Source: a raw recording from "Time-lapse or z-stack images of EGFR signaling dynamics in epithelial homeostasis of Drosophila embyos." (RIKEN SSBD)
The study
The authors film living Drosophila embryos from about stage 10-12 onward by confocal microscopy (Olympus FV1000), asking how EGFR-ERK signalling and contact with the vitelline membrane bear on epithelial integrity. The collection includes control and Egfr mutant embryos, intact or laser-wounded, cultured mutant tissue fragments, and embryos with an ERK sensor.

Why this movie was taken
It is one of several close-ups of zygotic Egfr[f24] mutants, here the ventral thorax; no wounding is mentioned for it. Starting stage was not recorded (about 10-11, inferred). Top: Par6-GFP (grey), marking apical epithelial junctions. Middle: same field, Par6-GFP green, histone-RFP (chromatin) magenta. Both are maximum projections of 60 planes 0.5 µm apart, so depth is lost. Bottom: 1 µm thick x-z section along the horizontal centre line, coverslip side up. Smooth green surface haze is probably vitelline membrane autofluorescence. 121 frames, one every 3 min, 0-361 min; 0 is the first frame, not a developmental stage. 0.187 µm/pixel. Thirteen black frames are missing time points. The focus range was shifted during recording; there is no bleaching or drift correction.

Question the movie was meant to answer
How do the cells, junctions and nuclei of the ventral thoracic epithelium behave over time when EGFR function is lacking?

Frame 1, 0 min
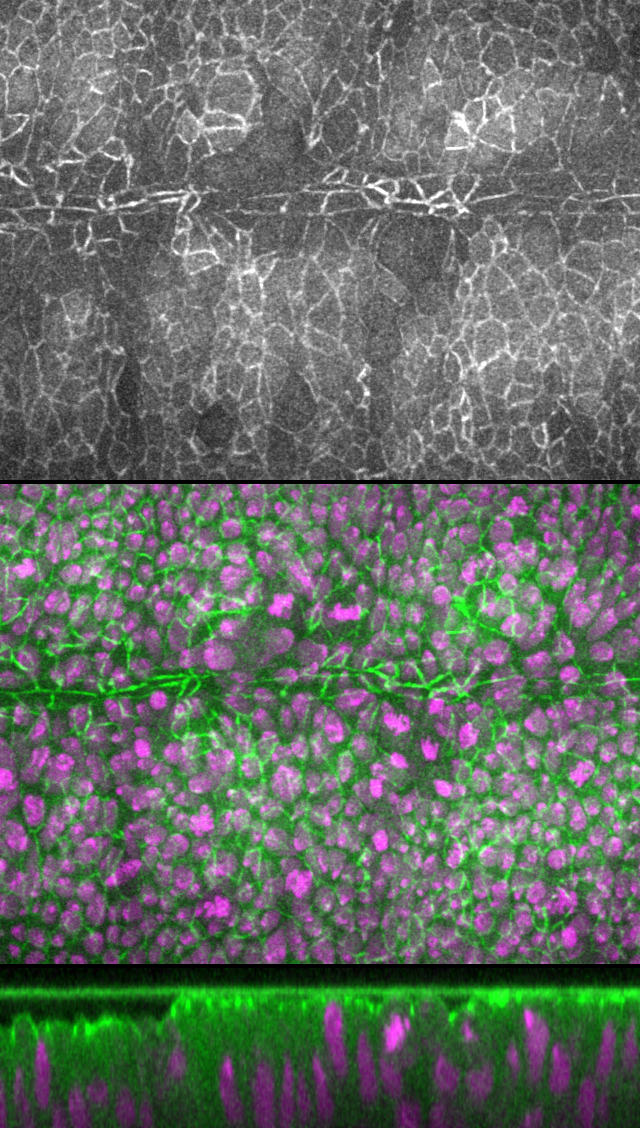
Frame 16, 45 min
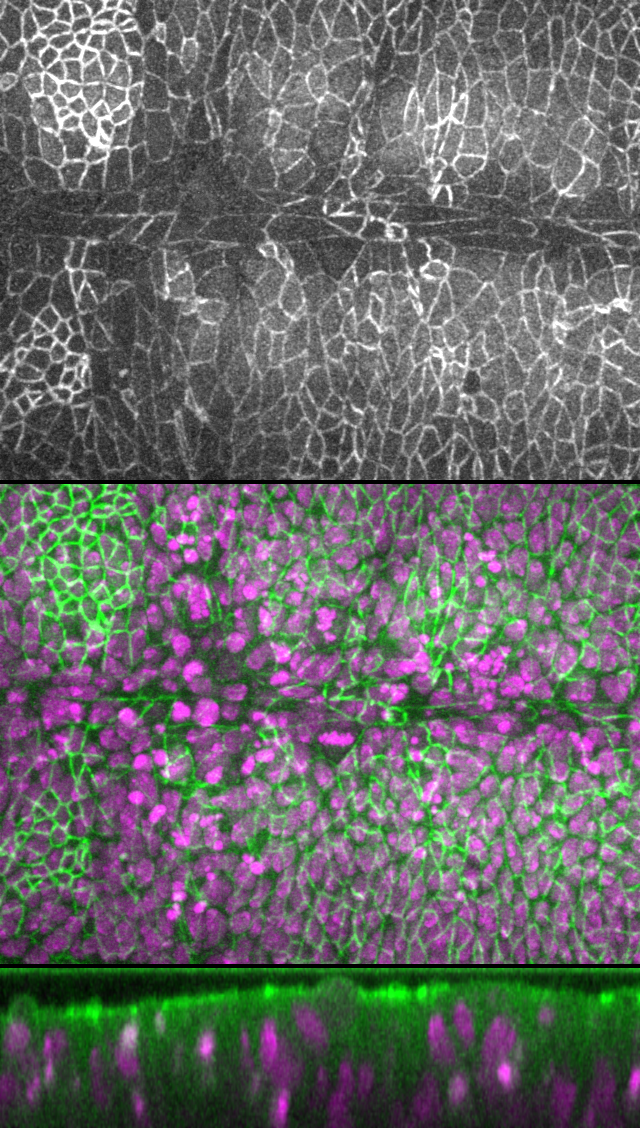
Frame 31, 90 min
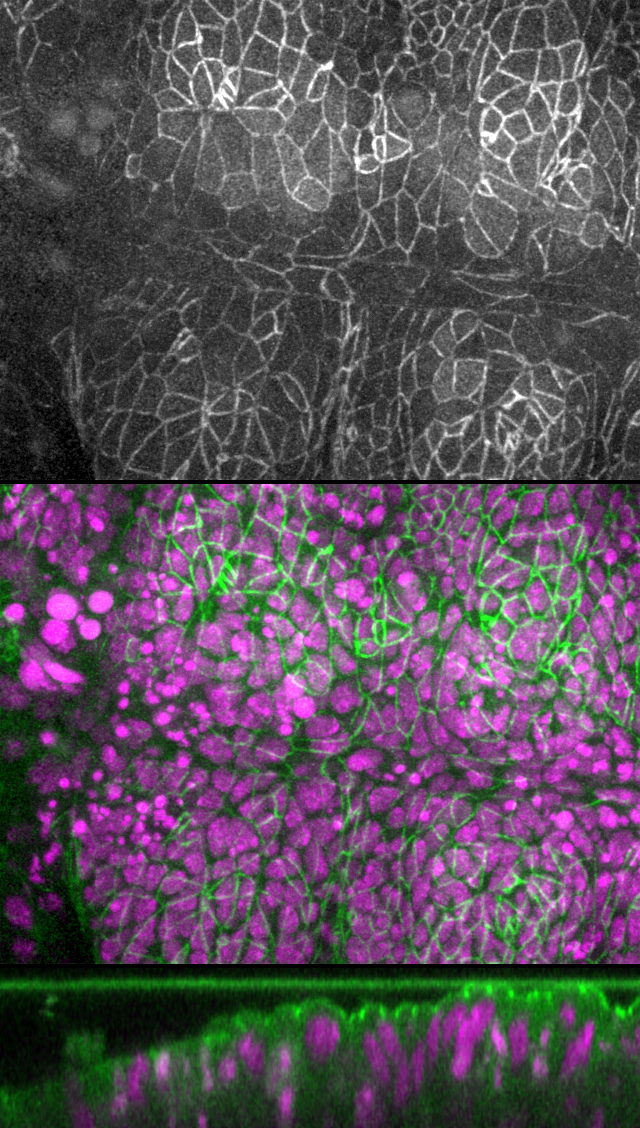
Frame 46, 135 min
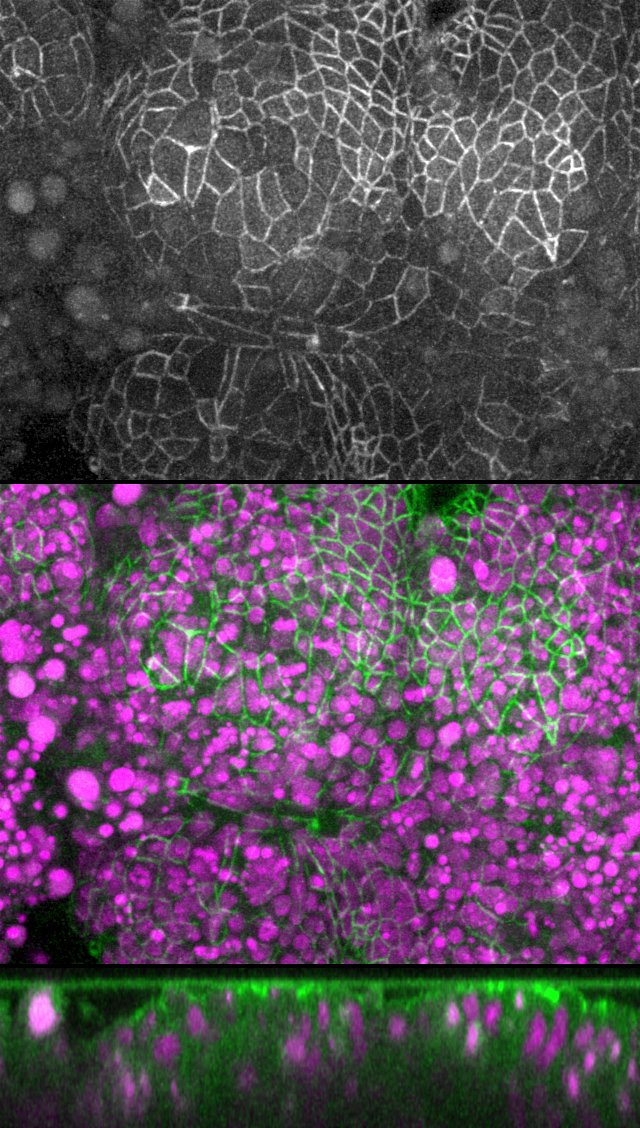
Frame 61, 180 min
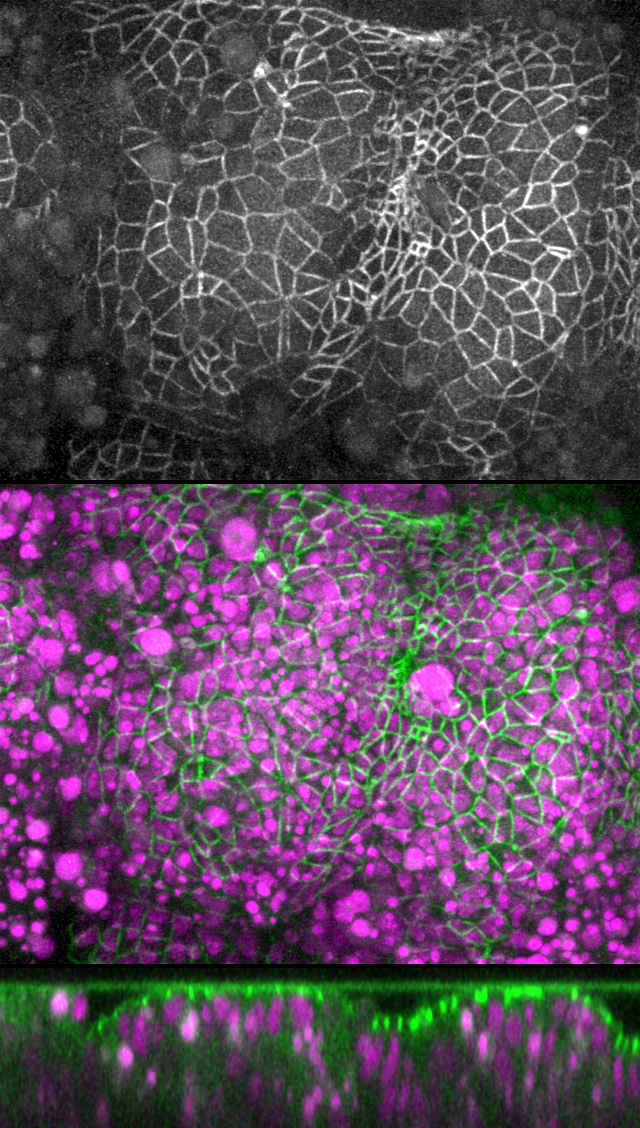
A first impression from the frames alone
Large loose chromatin bodies lie anteriorly long before a thoracic breach is visible. Seen: very bright, smooth, histone-rich bodies larger than ordinary nuclei appear anteriorly by 72 min and change shape and grouping at 81 and 90 min. Faint rounded Par6-positive bodies appear there too, and one chromatin-rich body lies in the gap in section at 135 min. Strong evidence of a breach in view comes only at about 292 min. Inference: if these are macrophages, the surface may already have opened further anteriorly, perhaps in the head, so the thoracic opening could be a spreading tear. Apically shed dying cells are the main alternative.

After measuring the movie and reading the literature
Loose cells appear before the thorax tears
In one fly embryo lacking the EGF receptor, large bright-nucleus cells appear at the head end, some seen loose under the eggshell membrane, about two hours before the thorax in view opens, fitting the published account that collapse starts in the head and sweeps backward.

Three tests that this finding needs could not be met here. The bodies' exit from a parent tissue is not seen, no death or macrophage marker is present, and no control movie was offered. For 66-90 min no depth section cuts a large body, so their position then is inferred.

What is seen, in one Egfr mutant embryo, is this. No large histone-bright body is detected in sampled frames up to 60 min. One enters at the upper, lateral edge at 66 min, and three are present at 69 and 72 min. Their median projected area is 19 µm², against 7 µm² for 472 ordinary nuclei seen largely end-on. Most have a diffuse Par6 haze without a junctional ring.

In section, 7 of 7 anterior detections above 10 µm² in frames 23-48 are shallow, 2.6-7.7 µm below the vitelline membrane. By eye only 3 of the 7, at 93 and 96 min, hang in open dark gap; 4, at 135-141 min, rest against the membrane beside a gap. An automatic test for a dark surround failed its control and gave 4-6% for the main bodies at 135-141 min, so the gap claim rests on the earlier sections. A smaller object at 72 min lay 18.5 µm deep, and many small dots are likewise inside the tissue.

The first reader's breach time is late. The upper edge of the junctional net is sharp and retreating by about 192-226 min. The bodies still come about two hours earlier.

Both other mutant movies show apical bodies before local loss of junctions. The nearest paper, PMC10108703, already reports apical extrusion in the head and salivary region, early amnioserosal loss and posterior spread, and its Fig. 4G caption marks extruded cells in this panel. So the inference of a collapse spreading from the head is theirs. A pre-existing hole further forward is untested here; extrusion alone would also give loose cells.

Macrophage identity is not supported, nor excluded. Early bodies are more compact than the rosettes of later hours (median solidity 0.929 versus 0.844), but 22% of early detections are not compact, and crowding lowers the later value. They move faster than small dots (2.1 versus 0.76 µm/min, lower bounds), a comparison biased by sparseness; a joint shift of three bodies at 75 min suggests drift.

Could processing have produced this? Maximum projection can bring deep bodies to the surface, which is why only sectioned bodies are claimed as loose; saturation exaggerates smoothness, and z-scan motion can stretch shapes. None of these explains the bodies sectioned at 93-96 min. What remains new is small: lateral entry, seen once.

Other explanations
1. Macrophages escaped through an anterior or amnioserosal opening, about 0.2. For: crescent and elongated forms and a bright inclusion beside a dimmer nucleus in green cytoplasm at frames 32-33; motion faster than the small dots; early amnioserosal loss in the paper. Against: few rosettes then; three bodies shift together at 75 min as drift would give; fast motion during a z-scan can stretch shapes; no marker.
2. Cells or corpses beneath the ectoderm seen through the projection, about 0.1. Not excluded for frames 23-31 and true of many small dots: row-240 spots in frames 20 and 25 lie 17.6 and 18.5 µm deep. Excluded by eye for the 3 detections at frames 32-33.
3. In-plane mitotic cells, under 0.05: bodies are loose at frames 32-33, and the paper found no mitotic cells among extruded ones.
4. Focus, splice, bleaching or saturation artefact, under 0.02 for existence: projection and section agree, bodies persist for many frames, no brightness jump at onset. Saturation does affect apparent smoothness.

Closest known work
PMC10108703 (opened; nearest): same mutant and the panel this movie supplies; apical extrusion in head and salivary region, head-first spread. Left as new: only that the first loose bodies here enter from the lateral edge rather than visibly from the pit, in one embryo. PMC6231689 (opened, keyword passages only): EGFR and epidermal survival; the only passage returned was fixation. PMC5829512 (opened, keyword passages): crumbs embryos lose ventral epidermal integrity; different gene, no such bodies in the passages seen. PMC8060507 and PMC7612538 (search abstracts only, not opened): macrophage migration and corpse clearance in fly embryos; the abstract text shown does not mention the perivitelline space.

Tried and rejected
Origin from the salivary pit inside this field: not seen; first entry is at the top edge. Dark-ring gap test: failed its control, discarded. Depth alone: overlaps superficial nuclei once the sheet meets the membrane, after about frame 36. Nearest-neighbour speeds: 3-min spacing makes identities ambiguous and density biases the comparison; not treated as tracks. Solidity as a macrophage test: confounded by crowding and saturation.

